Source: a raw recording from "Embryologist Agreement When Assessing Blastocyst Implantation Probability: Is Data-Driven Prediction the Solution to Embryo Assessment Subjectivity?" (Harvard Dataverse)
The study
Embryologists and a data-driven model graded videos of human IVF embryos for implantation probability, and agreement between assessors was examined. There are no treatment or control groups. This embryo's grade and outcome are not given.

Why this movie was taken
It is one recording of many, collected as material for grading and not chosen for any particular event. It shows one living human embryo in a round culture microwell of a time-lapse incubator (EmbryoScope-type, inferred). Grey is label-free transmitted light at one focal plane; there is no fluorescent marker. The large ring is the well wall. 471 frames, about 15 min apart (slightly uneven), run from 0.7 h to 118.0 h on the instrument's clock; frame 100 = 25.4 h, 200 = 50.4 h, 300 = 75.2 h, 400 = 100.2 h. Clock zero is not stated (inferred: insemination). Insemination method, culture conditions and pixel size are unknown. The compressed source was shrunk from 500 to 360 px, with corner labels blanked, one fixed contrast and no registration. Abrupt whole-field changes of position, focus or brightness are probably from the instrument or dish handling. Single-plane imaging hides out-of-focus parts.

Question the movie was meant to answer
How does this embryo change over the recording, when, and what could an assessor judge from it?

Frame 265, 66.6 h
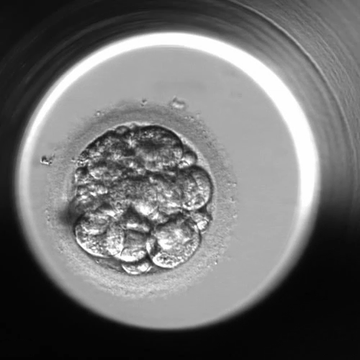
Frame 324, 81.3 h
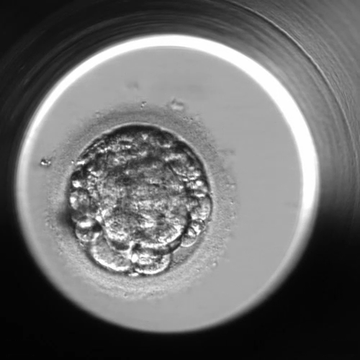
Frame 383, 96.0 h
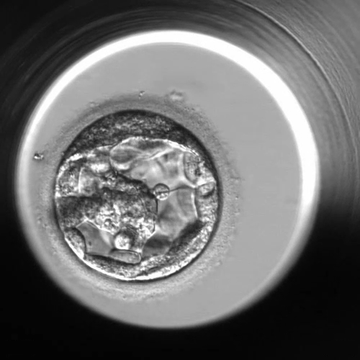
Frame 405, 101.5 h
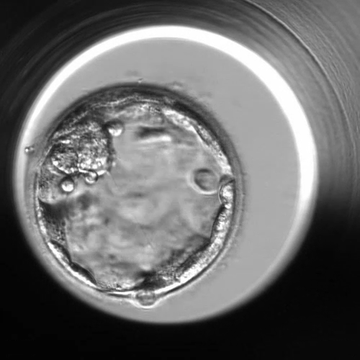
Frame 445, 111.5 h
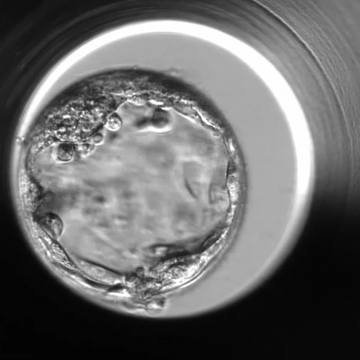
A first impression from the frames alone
A rim of excluded beads disappears as a continuous granular layer forms in the same place. Seen: distinct beads line the rim at 84.3 and still at 87.8 h, but by 91.0 h that rim is smooth and a broad dark granular crescent lies there. Flattening under pressure is the simple explanation, but the change occurs while the cavity is still small. Known: embryonic surface epithelia in other vertebrates can engulf dying cells and debris. Inference: the new trophectoderm may incorporate or engulf beads, which would make its granularity a record of cleared fragments. A focus shift is possible because a particle on the coat is blurred at 91.0 h.

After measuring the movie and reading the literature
Fragments at the rim probably flattened, not swallowed
Small fragments around one human embryo lose their outlines as it fills with fluid, but when it later shrinks some material still lies outside its surface layer against the shell, so squashing fits better than swallowing, although no single fragment could be followed all the way.

The decisive test, following single fragments to their fate, could not be done: none of the beads could be traced through frames 349-352 to the later collapse. What follows is the best reading without it.

As this human embryo begins to fill with fluid, small round fragments at its edge lose their outlines. They are clear at frames 330-343, and on the right they lie outside an inner cell layer until about 348. By 363-366 the rim looks smooth and granular. A lasting loss is measurable in only one of five rim sectors, the upper right, where the texture index falls from 20-23 to about 5 and blobs from 7.0 to 1.7. Around the whole rim the blob count barely falls, because granules are counted too. The dark crescent's own sector had few distinct beads beforehand. A brief blur at frame 363 is real, but sharpness returns without those beads.

The proposed meaning, that trophectoderm takes the beads in and its granularity records them, is not supported: no bead was seen entering a cell. The movie also offers a natural test. At 105.8 h (frame 422) the blastocyst shrinks and its outer layer peels off the zona. At the lower right a granular wedge stays on the zona, separate from the retracted epithelium, for at least four frames. A granular layer is seen at that position in sampled frames back to the lens that still showed beads at 357-359. There, the layer that replaced the beads appears to lie outside the epithelium.

Material outside the epithelium was seen in both abrupt collapses available, here and in EQWJ_737 at frame 445. EQWJ is weaker than it first looked: some exposed bodies are tied to the epithelium by strands, so they may be surface cells pulled off. The wedge here adjoins a zona opening and could likewise include trapped trophectoderm. Visible rim bodies are lost as the cavity fills in two of three other embryos; the third keeps its fragments visible while it has no large cavity.

Seen: loss of outlines, and material outside the epithelium later. Untested: that these are the same objects, and that pressure flattens them. Flattening and concealment is the likeliest account (about 75%). Engulfment of some beads stays possible; it is established for dying mouse cells and reported for microspheres in human trophectoderm.

The nearest paper opened found fragments hidden under the zona in over 42% of expanded bovine blastocysts. Only a filmed human illustration is added: a smooth rim in an expanded blastocyst need not mean that fragments were cleared.

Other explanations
1. Trophectoderm engulfs a noticeable share of beads: about 12%. For: right-rim beads become undetectable within a few frames; granule-scale blobs persist; human trophectoderm is reported to take up microspheres and mouse trophectoderm engulfs dying cells. Against: 0 beads seen entering a cell, and the granular layer in the best sector lies outside the trophectoderm at collapse.
2. Focus shift as the sole cause: about 2%. The blur at 363 is real, but sharpness recovers without the upper-right beads.
3. Beads moved out of plane: about 30% as a contributor, about 5% as the main cause; one plane cannot exclude it.
4. Excluded cells re-join the trophectoderm, and the wedge or exposed bodies are trophectoderm left behind: about 15% for the larger bodies. For: an oval body in EQWJ joins the smooth rim at 349-360; strands tie exposed bodies to the trophectoderm at 445. Against: the wedge in the main movie is separated from it by a distinct dark boundary at 424.
5. Loss through the zona opening: about 5% for this event; blebs appear outside only from about 395-398.
6. Lysis of fragments in place: possible contributor, not testable here.

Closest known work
PMC7813684 (opened): nearest. Over 42% of expanded bovine blastocysts had cells or fragments between embryo and zona, difficult to establish before mechanical separation. Same: subzonal fragments hidden in expanded blastocysts. Differs: bovine, end point. Left as new: only the filmed sequence in human embryos (outlines lost during filling; material outside the epithelium at a natural collapse), in 2 embryos and without end-to-end tracking.
PMC8356461 (opened) and PMC10310642 (abstract only): human blastocysts leave expelled cells or debris in the zona after hatching; genetic tests, not tracking.
PMC6077517 (opened): EmbryoScope film of a fragmented human embryo, fragments 'pushed aside' at blastocyst stage, with collapse and re-expansion; no fragment tracking in the passages read.
PMC9883889 (opened): partial compaction with cell exclusion or extrusion in human time-lapse; a different question.
PMC8085119 (opened): mouse blastocysts; 20-26% of TUNEL-positive nuclei internalised by neighbours, including in trophectoderm; about 9.5% extruded. Supports the engulfment rival in principle.
PMC8836137 (opened): review citing Li 2016 (human trophectoderm takes up microspheres; original not opened) and filmed fragment reabsorption into blastomeres.
PMC13522565 (abstract only): zebrafish epithelial clearance of dying cells.

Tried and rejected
Blob count round the whole rim: did not show a clear loss (35.0 to 27.4-30.0); it counts granules as well as beads. Only the upper right falls clearly, and its count is back to 6.2 at 387-395, when the cell layer itself has changed.
Low-texture cavity proxy: failed to detect even the visible cavity, so no cavity-size number is claimed.
Index rise at collapse in the upper right (19.2 and 21.9 at frames 423-424): not used as reappearing beads, because the detached epithelium and a poor circle fit contaminate it.
Bright texture in the gap at 422-424 may be out-of-focus cells and was not counted.
Earlier claim that EQWJ uncovers old fragments: narrowed after the close view showed strands to the trophectoderm.
One-to-one bead tracking: not possible across frames 349-352.
Projection, averaging, excerpting: the source is a single plane with no projection; every frame in the span is kept for the main movie; the polar unwrapping only resamples and the change is visible in raw crops. Downscaling and compression could hide thin flattened beads, which would favour concealment over true loss.

